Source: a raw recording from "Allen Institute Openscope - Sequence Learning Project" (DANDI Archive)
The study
Head-fixed mice on a running wheel passively watch three 2 s natural movie clips (A, B, C) while two-photon microscopy images four visual cortical areas at two depths each. Random-order sessions come before and after training in the fixed order A-B-C. The project asks whether cortical neurons come to predict a learned sequence, and whether this is common to several areas.

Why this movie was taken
It is one of many recordings, not chosen for what it shows, and may be uneventful. It covers repeats 208-218 of 500, 21 min into a training session with no earlier one on record. Awake female mouse 703102 (134 days, Cux2-CreERT2;Camk2a-tTA;Ai93) has GCaMP6f, brighter when a cell fires, in upper-layer excitatory neurons. The plane is posteromedial visual cortex (PM), 267 µm deep. Left: fluorescence. Right: the same field as dF/F against each pixel's clip median, black 0% to white +36%; flickering speckle is noise. It lasts 59.32 s in 142 frames, about 0.42 s apart, each averaging 4 raw frames; pixels 1.21 µm. Clips run back to back: A starts at 0.8 s, B at 2.8 s, C at 4.8 s, then on in that order. Mean running speed is 36-52 cm/s throughout. Motion was corrected by the authors; averaging and smoothing blur brief events, and steadily active cells may look dark on the right.

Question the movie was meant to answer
Which cells in this field change brightness, when, and does this relate to the clips?

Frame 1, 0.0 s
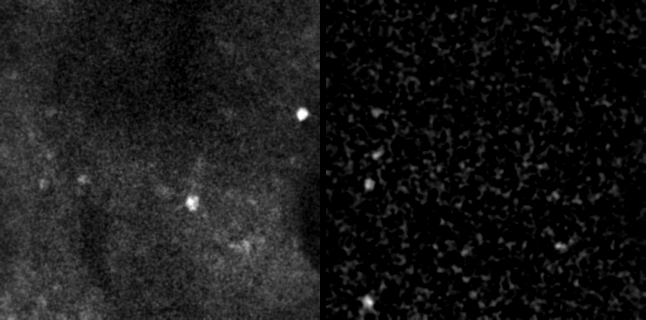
Upper-layer excitatory neurons in PM, a higher visual area, take input from primary visual cortex and other sources and exchange signals with local neighbours, so their firing can reflect the picture, the animal's running and possibly what it expects next. Spikes let calcium in through voltage-gated channels; GCaMP6f binds it and brightens within tens to hundreds of milliseconds, then fades over roughly a second or less, so a single frame reports recent firing rather than single spikes. Repeating A-B-C lets us ask which cells fire at a fixed point in the cycle, but a prediction signal would need comparison with random-order sessions.

The mouse is running fast, and the later part of clip C is on screen. The population is sparsely active: four or five cell-sized spots, mostly along the flank of the field opposite the brightest soma, stand above their own medians in dF/F, while the dim central region holds only noise. The two brightest somata are nearly absent from dF/F, so they are at about their usual level; steady firing, high expression or an unhealthy, indicator-filled cell could each explain that. Most neurons are dim against diffuse neuropil, as expected of low resting calcium, and the dark bands are probably shadows of overlying vessels.

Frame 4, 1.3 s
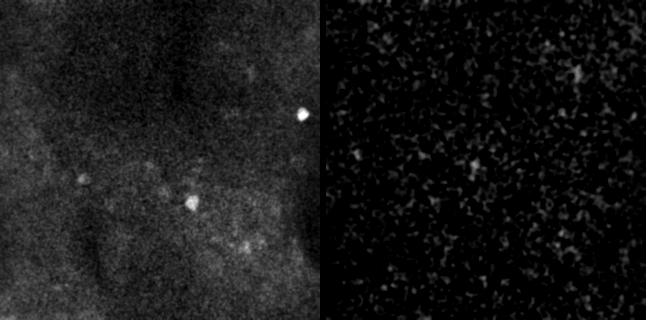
Different neurons fire briefly in turn as clip C gives way to A, so this patch of PM stays sparsely active rather than responding together at the clip change. The flank cells that were above baseline at the start fall back by 0.4 s, while one neuron farther along that flank brightens further, then fades by 0.8 s. Around A's onset, a neuron beside the vessel shadow on the opposite flank rises sharply for one frame, with a fainter neighbour, and both are back in the noise by 1.3 s, when a few weaker spots appear elsewhere.

Rises and losses this fast fit short spike bursts, with calcium soon cleared and GCaMP6f releasing it. The neuron at A's onset might be driven by the new picture, but one event timed to about 0.4 s cannot separate that from late C activity, running or chance. The two brightest somata remain steady.

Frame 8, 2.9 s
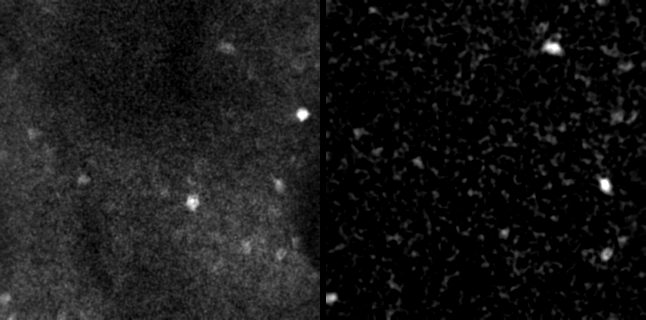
More neurons fire strongly during clip A than around its onset, still staggered rather than together. A neuron between the brightest edge soma and the dim central region, only faintly up at 1.3 s, jumps at 1.7 s and is nearly back to baseline by 2.5 s, as expected of a short burst. Beside the large vessel shadow, another neuron brightens at 1.7 s along a thin process as well as its body, peaks at 2.1 s and remains well above its median at 2.9 s, so it probably kept spiking. The process fades before the soma, fitting calcium from back-propagating spikes in a thin dendrite, where a high surface-to-volume ratio speeds clearance.

Two more, one elongated in the dim region and one at the field edge, rise by 2.5 s, before B begins, so B's picture did not trigger them. Late-A content, running or expectation of B remain possible; later repeats will show which timings recur.

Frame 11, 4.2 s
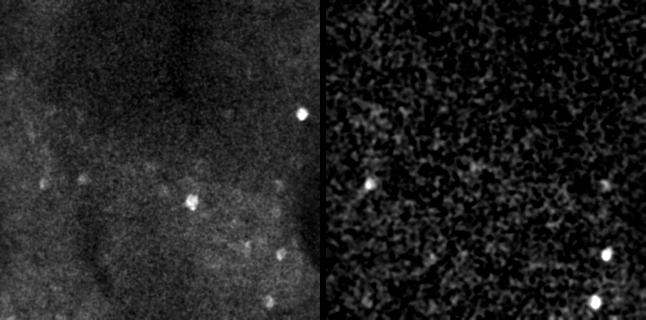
The active set turns over during clip B: the neurons carried over from late A fade, and different ones fire well after B's onset. The elongated neuron in the dim region and the one at the field edge drop to about half or less of their peaks by 3.4 s and are in the noise by 3.8 s, so B did not sustain their firing. The neuron beside the vessel shadow stays bright at 3.4 s, then declines but is still slightly up at 4.2 s. So slow a fall probably means spiking tapered off rather than stopped, or that calcium built up.

Farther along that vessel, a neuron modestly raised at 2.9 s nearly fades by 3.4 s, then jumps at 3.8 s and stays high, as expected of two separate bursts. By 4.2 s two more neurons, one near it and one on the opposite flank, rise abruptly. The diffuse signal of the whole field also steps up by about 4% at 3.4 s and stays up to 4.2 s, so neuropil may be responding to B, though screen light reaching the detector could add to it. The cells' bursts come about 0.6 to 1.4 s into B, too late for a simple onset response; mid-clip content, running or chance could drive them. The two brightest somata remain steady.

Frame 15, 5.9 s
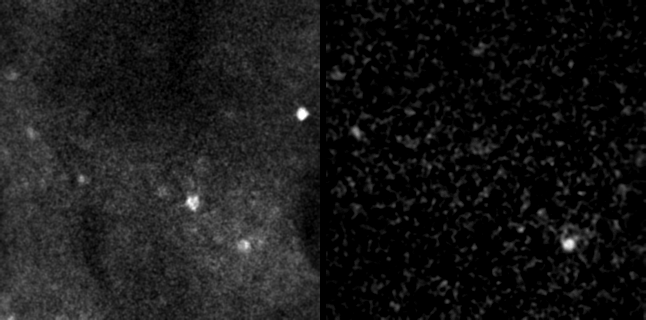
The late-B neurons stop firing together, and few somata fire through C's onset before other cells take over. All four neurons raised at 4.2 s collapse by 4.6 s. The whole field's dF/F also dips by about 4% then, as B ends, and rebounds by 5.0 s, 0.2 s into C, to its highest level so far. Neuropil tracking the picture could do this, and so could screen light; a swing this fast is quick for GCaMP6f alone. The dip may exaggerate the cells' fall, but when the background recovers they stay near baseline, so their bursts did end before C began.

No neuron jumps at 5.0 s. At 5.5 s a narrow streak beside the large vessel shadow flares for one frame; it may be a dendrite or the edge of a soma, though vessel-edge motion could mimic it. By 5.9 s a resting neuron between the brighter central soma and that vessel rises sharply, about 1.1 s into C, and one on the opposite flank rises weakly. Their lag again suggests later clip content rather than the clip change itself, but one pass cannot exclude running or chance.

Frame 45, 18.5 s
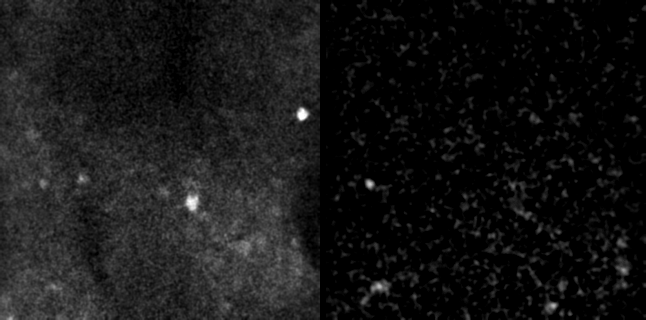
One PM neuron has now fired at the same point in three successive cycles, the first sign of clip-locked spiking. The neuron between the brightest soma and the dim region, which jumped 0.9 s into the first A, bursts again about 0.8 s into A at 7.6 s and 0.7 s into A at 13.5 s, and stays near baseline in mid-B and C. The elongated neuron in the dim region fires one of the interval's strongest bursts, from late A at 8.4 s through B to 10.1 s, but stays quiet in the next late A. The vessel-side neuron that burst twice in the first B does so again at 8.8 and 9.7 s and rises weakly at 15.1 s.

Others recur less reliably. The neuron between the brighter central soma and the vessel, active 1.1 s into C at 5.9 s, peaks late in the next C (12.2 s) but is near baseline in the third at 18.5 s. During B, a neuron near the brighter central soma rises at 15.6 s, peaks at 16.4 s and is gone by 17.7 s, probably one extended burst.

The diffuse signal also follows the clips, low in A and high in B. Repeated clip content could explain these recurrences; prediction is untested.

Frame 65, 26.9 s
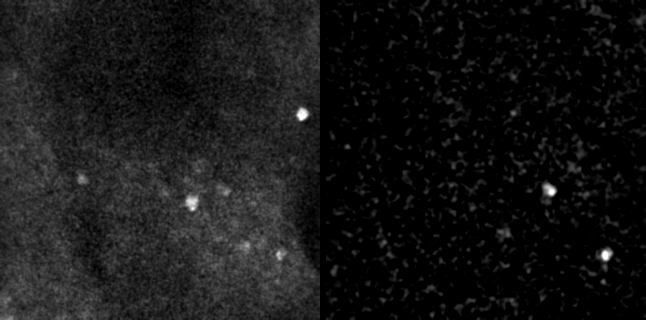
The neuron beside the large vessel shadow has fired around B's onset in every cycle so far, though weakly in the third, which makes it the clearest candidate for sequence-locked activity. It is bright 0.2 s into B at 21.0 s, strong again at 21.9 s, faded by 22.7 s, then bright 0.1 s into B at 26.9 s. Allowing for visual delay and indicator rise, its spikes may begin in late A, so A's ending, B's onset or expectation of B could each drive it. It also fires off phase at 24.4 s, 1.6 s into C. A close neighbour flares in mid-B at 21.9 s, as it did at 9.7 s.

The neuron at the field edge that fired late in the first A bursts late in A again at 20.6 s. The mid-A neuron skips the A that began at 18.8 s and rises only weakly at 25.7 s, so its response fails in some passes.

Next to the brighter central soma, another neuron brightens at 25.2 to 25.7 s, is almost at baseline at 26.1 s, then fires most strongly at 26.5 s, before B begins. It was quiet at 21.0 s, so it is less reliable. The field-wide dip at 26.1 s may exaggerate the silence then, but a dip in mid-A is usual here.

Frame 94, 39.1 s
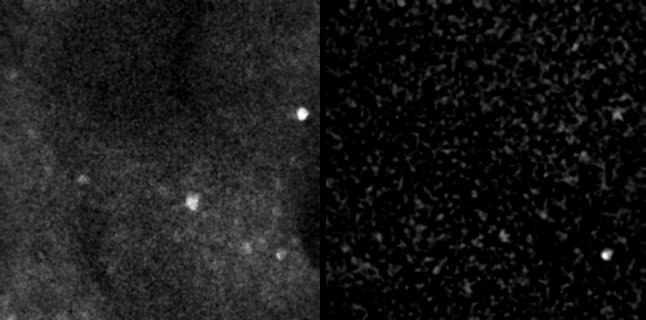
Two neurons keep their places in the sequence, one in mid-A and one around B's onset, so sequence-locked spiking looks much more likely. The neuron between the brightest soma and the dim region, absent or weak in the last two passes, fires its largest burst at 31.6 to 32.4 s, from 0.8 s into A, and fires again at 37.4 to 37.9 s. In that later A, another with a process by the vessel fires with it, as in the first A.

The neuron beside the large vessel shadow begins to rise near B's onset at 32.8 to 33.2 s, strengthens to 34.1 s, is gone early in C, stays silent 0.5 s before the next B (38.3 s) and is bright 0.3 s into B at 39.1 s. Its spikes therefore probably begin around B's onset, though the field-wide low of mid-A could hide weak earlier firing. The end of A, B's opening picture and expectation of B remain possible.

Other firing is looser. The companion near the brighter central soma is quiet at both B onsets but fires in mid-A at 37.4 s, so it has no fixed phase. The resting neuron between that soma and the vessel rises late in C (36.2 s).

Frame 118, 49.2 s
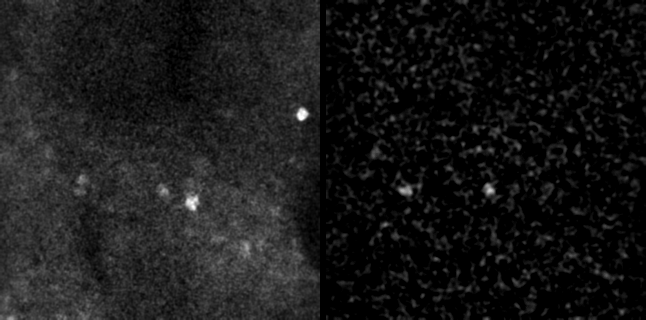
The neuron beside the large vessel shadow again begins firing at B's onset, so its lock to the sequence now looks firm: it is quiet 0.2 s before B (44.6 s), bright by 45.0 s, still strong at 45.8 s and near baseline by 46.7 s. It also fires off phase at 42.5 s, 1.6 s into C, as it did at 24.4 s. The neuron between the brightest soma and the dim region also keeps its phase, rising at 43.3 s, peaking at 43.7 s in mid-A and fading before B. On the opposite flank, a neuron fires early in C at 41.6 and 47.5 s, as it did at 23.6 s, a third candidate for a fixed place in the cycle.

Different neurons along the vessel hold different times. One nearer the vessel's edge fires about 1.5 s into B in both cycles (40.4 and 46.3 s), while the close neighbour of the B-onset neuron flares alone at 48.8 s, as C gives way to A.

Other firing is irregular. The resting neuron thought to prefer late C rises in late B instead, and an elongated cell by the vessel fires at 42.1, 45.4 and 47.1 s, dipping at 46.3 s between the last two, as expected of separate bursts. The background is high in B and dips briefly as it ends, which does not explain this turnover. Expectation remains untested.

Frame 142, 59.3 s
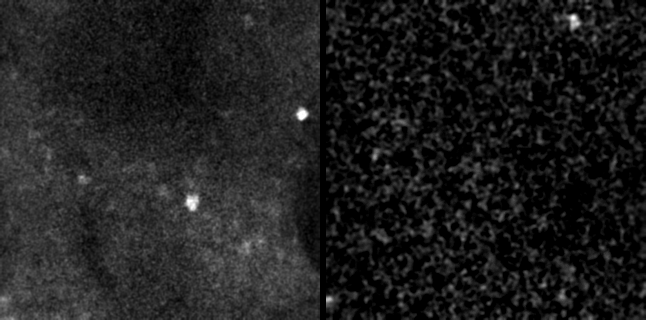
The neuron beside the large vessel shadow keeps its place once more, and the brighter central soma, steady until now, fires a burst of its own. The vessel-side neuron is bright at B's onset at 50.9 s, silent 0.4 s before the next B (56.4 s), bright 0.4 s into it, strongest at 57.6 to 58.1 s and gone early in C. At 57.6 s the central soma jumps by almost a fifth for about a frame, with short processes radiating from it, so it is a living neuron that can still fire above its high resting level.

The interval's strongest event belongs to a neuron between that soma and the opposite flank, which bursts from 50.0 to 51.3 s, late in A, with a short process lit at 50.5 s; it was not seen firing so before. The elongated neuron of the dim region fires alongside it at 50.5 s and again in B at 51.3 s. The close neighbour by the vessel fires as C ends at 54.7 s, the same phase as at 48.8 s. The early-C neuron fires again at 53.4 s; it is barely up at 59.3 s, only 0.4 s into the last C, where the recording stops.

The mid-A neuron skips both these passes. PM therefore holds several neurons with fixed phases, many firing only in some cycles, among irregular ones; picture and expectation cannot be separated in a fixed order.

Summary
Upper-layer excitatory neurons in PM combine visual drive with local input and behavioural state. Their spikes admit calcium, and GCaMP6f reports it as a brief rise and decay. In this running mouse, cell firing stayed sparse: a few neurons fired in turn, mostly for one to a few frames. The diffuse signal, however, followed the clips in all ten cycles, falling about 2% soon after A began, rising about 2.5% in mid-B and again at C's start. That is probably neuropil input, perhaps with some screen light. The brightest soma stayed steady; the brighter central one fired one burst at 57.6 s.

The most reliable neuron, beside the large vessel shadow, rose near B's onset in all ten cycles (about 2.9, 8.8, 14.7-15.1, 21.0, 26.9, 33.2, 39.1, 45.0, 50.9 and 56.8 s), often with a second burst about 1 s into B. The third rise was weak. It fired off phase near 24.4 and 42.5 s. A neuron near the brightest soma fired 0.5-0.9 s into A in six cycles (1.7, 7.6, 13.5, 31.6, 37.4, 43.7 s), weakly in a seventh (25.7 s), and almost never at other times. A flank neuron fired early in C in seven cycles (5.5, 23.6, 29.4, 35.3, 41.6, 47.5, 53.4 s). Many others fired irregularly.

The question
The movie answers most of this. Many neurons change brightness; at least three are tied to the cycle, at mid-A, B's onset and early C, with weaker candidates at the C-to-A change and in late A. Ten matching cycles make chance very unlikely for the B-onset neuron, and the other two also recur more than randomly timed bursts would. Missed passes show that the clip alone does not decide whether a cell fires.

Fixed order cannot say what drives them. A random-order session from the same mouse two weeks later shows the same field. There, the neuron at the B-onset cell's position fired at the end of A, clearly in two of five presentations, both followed by grey, and more weakly once at an A-to-B change; it gave no clear response to the seven Bs that did not follow A. So late A, not B's picture, probably starts its firing. That could be A's closing frames, or an expectation of B learned over five training sessions. The diffuse signal kept much the same profile for each clip in random order, so it follows the current clip rather than the order. The mouse was still in that session, cells were matched by position, and the moment-to-moment effect of running is unknown.

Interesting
1. The B-onset neuron fires every cycle, but its burst strength and length vary, from weak near 15 s to strong near 4, 22, 34 and 57 s. Arousal, eye position or local inhibition may set its gain. The variation is clear, its cause a guess. Compare single-trial amplitude with pupil, gaze and running.

2. The same neuron's firing after A's end, even when grey follows, fits either a response to late A or a learned expectation of B. Few random presentations make this moderate evidence. All A-to-grey, A-to-B and C-to-B transitions, in the random sessions before and after training, would decide: a picture response should exist before training, an expectation should not.

3. Its close neighbour along the vessel fires as C gives way to A in seven cycles (0.8, 6.7, 12.6, 24.8, 42.9, 48.8, 54.7 s), and more weakly in mid-B (9.7, 21.9, 40.0 s). One neuron might respond to two parts of the sequence, or two structures might overlap. In the random-order session this site fired late in C twice, before C or grey, which favours late C over A as the driver, with low to moderate confidence. Full-rate traces with separate masks and neuropil subtraction could decide.

